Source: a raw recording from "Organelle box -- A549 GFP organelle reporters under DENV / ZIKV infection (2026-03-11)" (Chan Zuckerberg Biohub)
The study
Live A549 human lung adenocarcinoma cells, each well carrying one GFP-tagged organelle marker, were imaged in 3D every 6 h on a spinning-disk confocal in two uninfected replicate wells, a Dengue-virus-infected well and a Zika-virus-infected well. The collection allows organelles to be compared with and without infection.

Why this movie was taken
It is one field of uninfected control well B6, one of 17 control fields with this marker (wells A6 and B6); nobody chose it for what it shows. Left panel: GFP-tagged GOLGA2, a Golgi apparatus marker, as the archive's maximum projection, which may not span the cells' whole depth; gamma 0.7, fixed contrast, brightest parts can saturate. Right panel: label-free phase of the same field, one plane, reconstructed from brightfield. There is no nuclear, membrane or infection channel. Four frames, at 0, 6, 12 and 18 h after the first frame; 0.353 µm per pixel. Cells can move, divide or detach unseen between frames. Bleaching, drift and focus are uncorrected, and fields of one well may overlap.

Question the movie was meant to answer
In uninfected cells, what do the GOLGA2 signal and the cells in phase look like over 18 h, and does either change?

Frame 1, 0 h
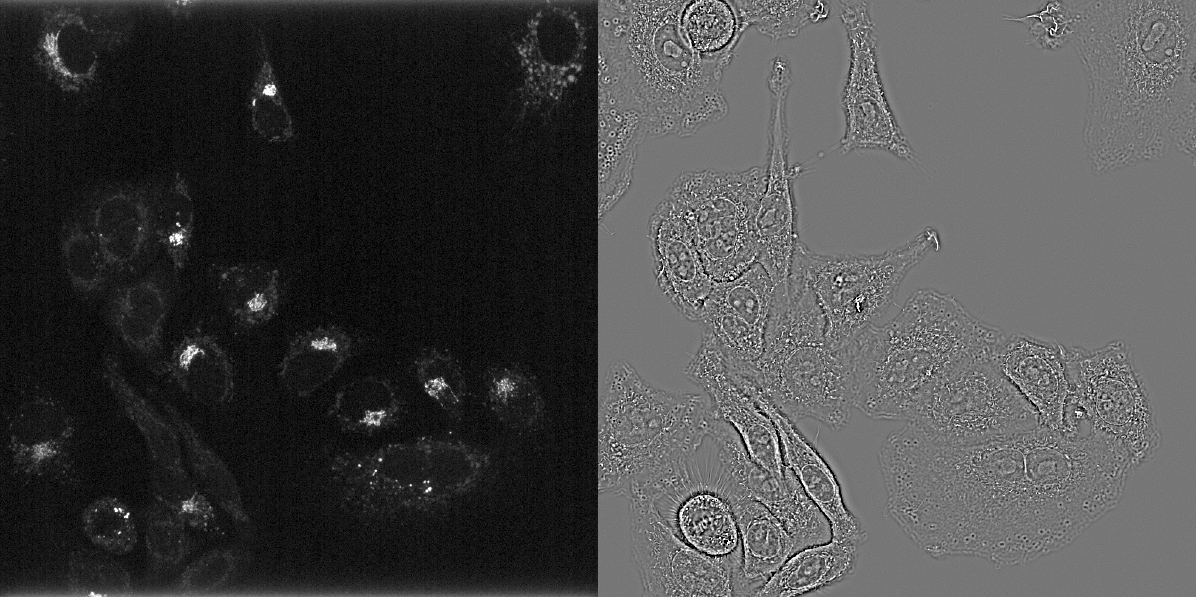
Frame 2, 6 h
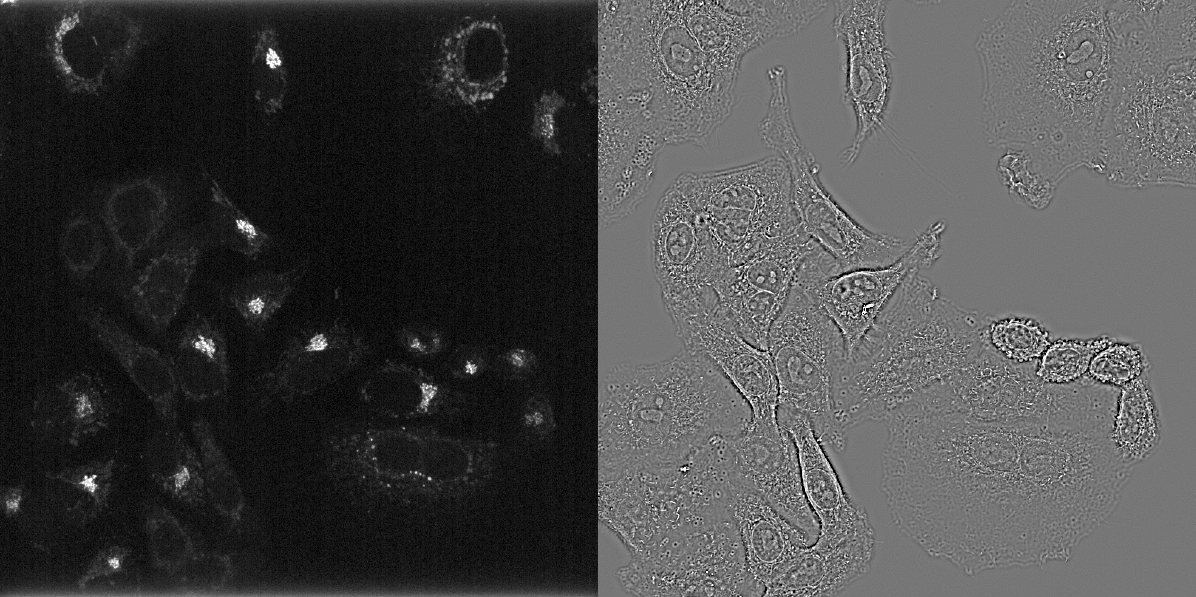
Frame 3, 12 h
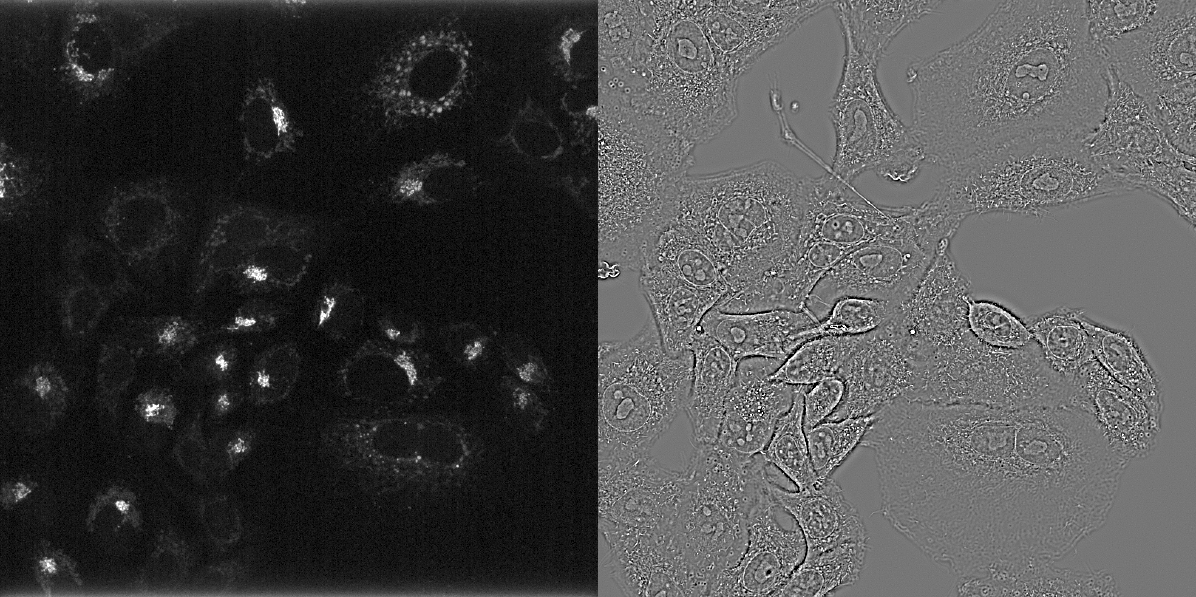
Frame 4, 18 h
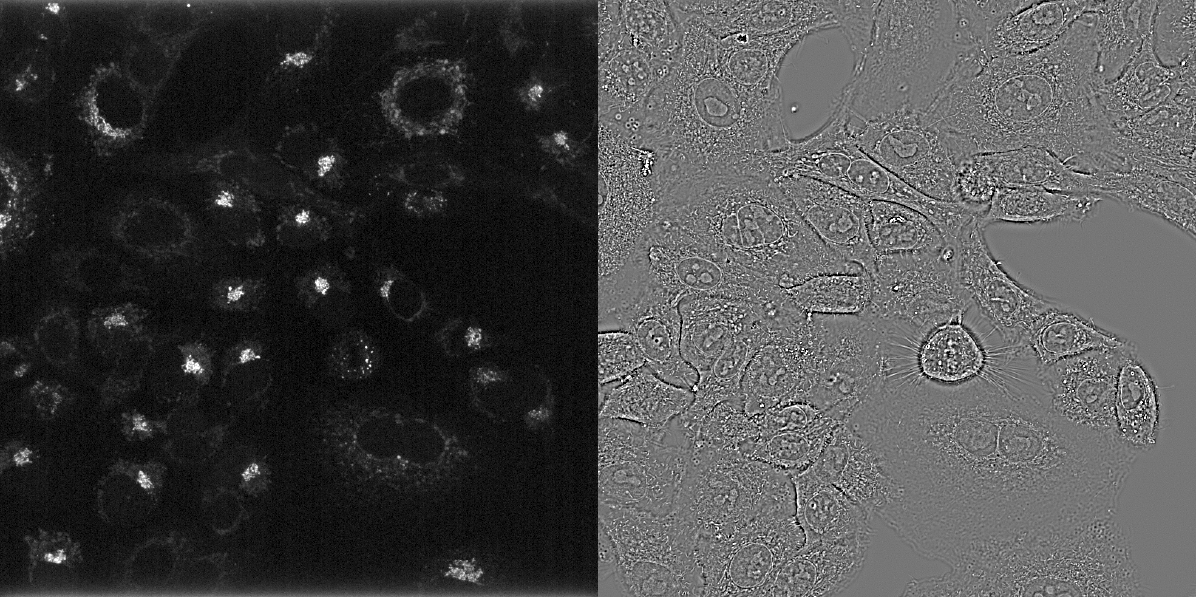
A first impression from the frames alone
A circumnuclear Golgi carries round GOLGA2 bodies that change in number over 18 h. Seen: this cell never forms a compact juxtanuclear ribbon. GOLGA2 encircles the whole nucleus, studded with round bodies that are most conspicuous at 12 h and fewer at 18 h, when a finer network dominates. Neighbours imaged with the same contrast show no such bodies. Inference: these may be swollen cis-Golgi, clustered vesicles, or Golgi membrane wrapped around or taken into lysosomes or autophagosomes. The fall in number by 18 h suggests a reversible or turning-over state, although focus and projection depth could contribute. This is an uninfected control, so the form could be mistaken for a virus effect.

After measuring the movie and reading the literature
Glowing granules around nucleus may not be Golgi
In one large flat uninfected cell, most of the small round glowing spots around the nucleus lie on granules visible without any label at 6, 12 and 18 h, so they may be naturally fluorescent or lysosome-like granules rather than an unusual Golgi, and their number does not clearly change.

What cannot be tested comes first: the data have no untagged cells, second fluorescence colour, lysosome marker or z-stack, so the cause of this signal is inferred.

Seen: one large flat uninfected A549 cell carries, in four of four frames, a full ring of round green bodies about 1.1 µm wide round its nucleus, with finer threads and no compact Golgi ribbon. The bodies are unsaturated and present from 0 h.

The reported change is not established. Counts were 33, 35, 43 and 35, or 23, 25, 35 and 25 at a stricter threshold. Twelve hours is highest, but by about the counting error, and blurring that frame removes much of the excess. Other Golgi stay equally sharp from 12 to 18 h, so whole-field defocus is not the demonstrated cause; local focus and projection depth remain possible.

The bodies' identity matters more. At 6, 12 and 18 h, 76 of 111 body detections lie on granules bright in label-free phase, against 27-29% for shifted positions. At 0 h, 8 of 25 do, no better than chance, which counts against the reading. Among brightness-matched peaks elsewhere in six movies, mostly ordinary Golgi, 338 of 1173 (29%) match, as expected by chance. The dimmest peaks in all six movies match at 50-70%, as a weak granular background would.

Other cells give mixed support. In another control well, a binucleate cell with a separate bright Golgi has dim green bodies on visible phase granules (28 of 33, and 13 of 15 in a second frame). A cell in a Dengue field is weaker, 29 of 61. A flat cell with a bright crescent Golgi usually scores lower but reached 16 of 25 at 18 h, so the test does not cleanly separate cell types. Pixel correlations overlap too.

My inference, about 55%, is autofluorescent lysosome- or lipofuscin-like granules in a cell with little reporter in a Golgi. Tagged GOLGA2 in lysosomes (22%) and dispersed Golgi elements (20%) remain open. The nearest paper opened, PMC11249248, reports lipofuscin in the GFP channel of treated fibroblasts but warns it is often weak in culture; this cell is brighter than the dim-ring cells. PMC6972958 describes stress-induced Golgi dispersal.

Maximum projection could merge small structures into round bodies, and comparing it with one phase plane could make Golgi in taller cells score too low. The record has no paper. No new biology is shown. For this one cell, the green bodies should not be scored as Golgi, or as a model for a viral effect, without an untagged control.

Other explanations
(1) GFP-GOLGA2 or its remnant in or on lysosomes/autophagosomes, about 22%. For: same phase match; brighter than dim-ring cells. Against: no positive evidence for the tag. Test needed: untagged control, LAMP1/LC3 in the same cell; not available.
(2) Dispersed or circumnuclear Golgi elements in a large flat cell, about 20%. For: punctate ring; no phase match at 0 h; 35 of 111 later body detections unmatched; crescent-cell counterexample at 18 h. Against: 59/83 strong bodies match phase at 6-18 h, brightness-matched peaks elsewhere do not.
(3) GOLGA2 condensates or another cause, about 3%. Published droplets are mainly nuclear; this nucleus is dark.
(4) Noise or display alone, under 1%: four frames, unsaturated, phase-registered.
For the 12 to 18 h decrease alone: counting error, local focus or projection depth suffice; turnover is not excluded.
PROJECTION: a maximum projection can merge overlapping small structures into round bodies and hide depth, so roundness and number could partly come from it. It would not by itself place bodies on phase granules. Conversely, phase is a single plane, so ordinary Golgi in taller cells may miss it and score falsely low. Six-hour spacing prevents following any one body.

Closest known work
Nearest opened: PMC11249248 (passages). Same: natural lipofuscin fluorescence in the GFP channel of cultured cells. Differs: drug-treated human fibroblasts, long exposure, no Golgi reporter. Left as new: only one example of possible confusion in a GOLGA2 reporter dataset; no new biology shown.
PMC6199859 (opened, passages): staurosporine flattens and enlarges A549 cells; no Golgi or autofluorescence passage returned.
PMC6972958 (opened, passages): Golgi stress disperses Golgi and degrades GM130, including A549 work. Bears on rival 2; imposed stress and fixed staining.
PMC7160038 (opened, passages): overexpressed GFP-GM130 makes round, mainly nuclear condensates in HeLa; here bodies are cytoplasmic.
PMC4691241 (not opened, abstract): GM130 regulates GABARAP and autophagy.

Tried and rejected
AGAINST MY READING: target at 0 h 8/25, control 0.30. Crescent cell 9/20, 9/20, 7/22, 16/25. Main-movie binucleate 6/24, 7/23, 9/21, 13/25: punctate but little phase match at first. DENV_8 18 h cell 29/61, so my earlier wording on it was too strong. Spearman with bright Golgi masked narrowed the contrast seen with Pearson: crescent up to 0.35, ribbon cells 0.12-0.37, binucleate up to 0.43, overlapping the target (0.31-0.49). Bright Golgi pixels reached 0.35, sometimes at or below the shift null. Ribbon-cell peak z reached 2.4 (4.0 with a one-pixel shift), crescent 4.0; ribbon cells gave few peaks, so weak negative evidence.
FOR: brightness-binned test in six movies.
Counts: two detectors and a blur control; change not beyond error.
NOT RUN: untagged, spectral, bleaching, z-stack and LAMP1/LC3 tests (no data); other control fields not opened.

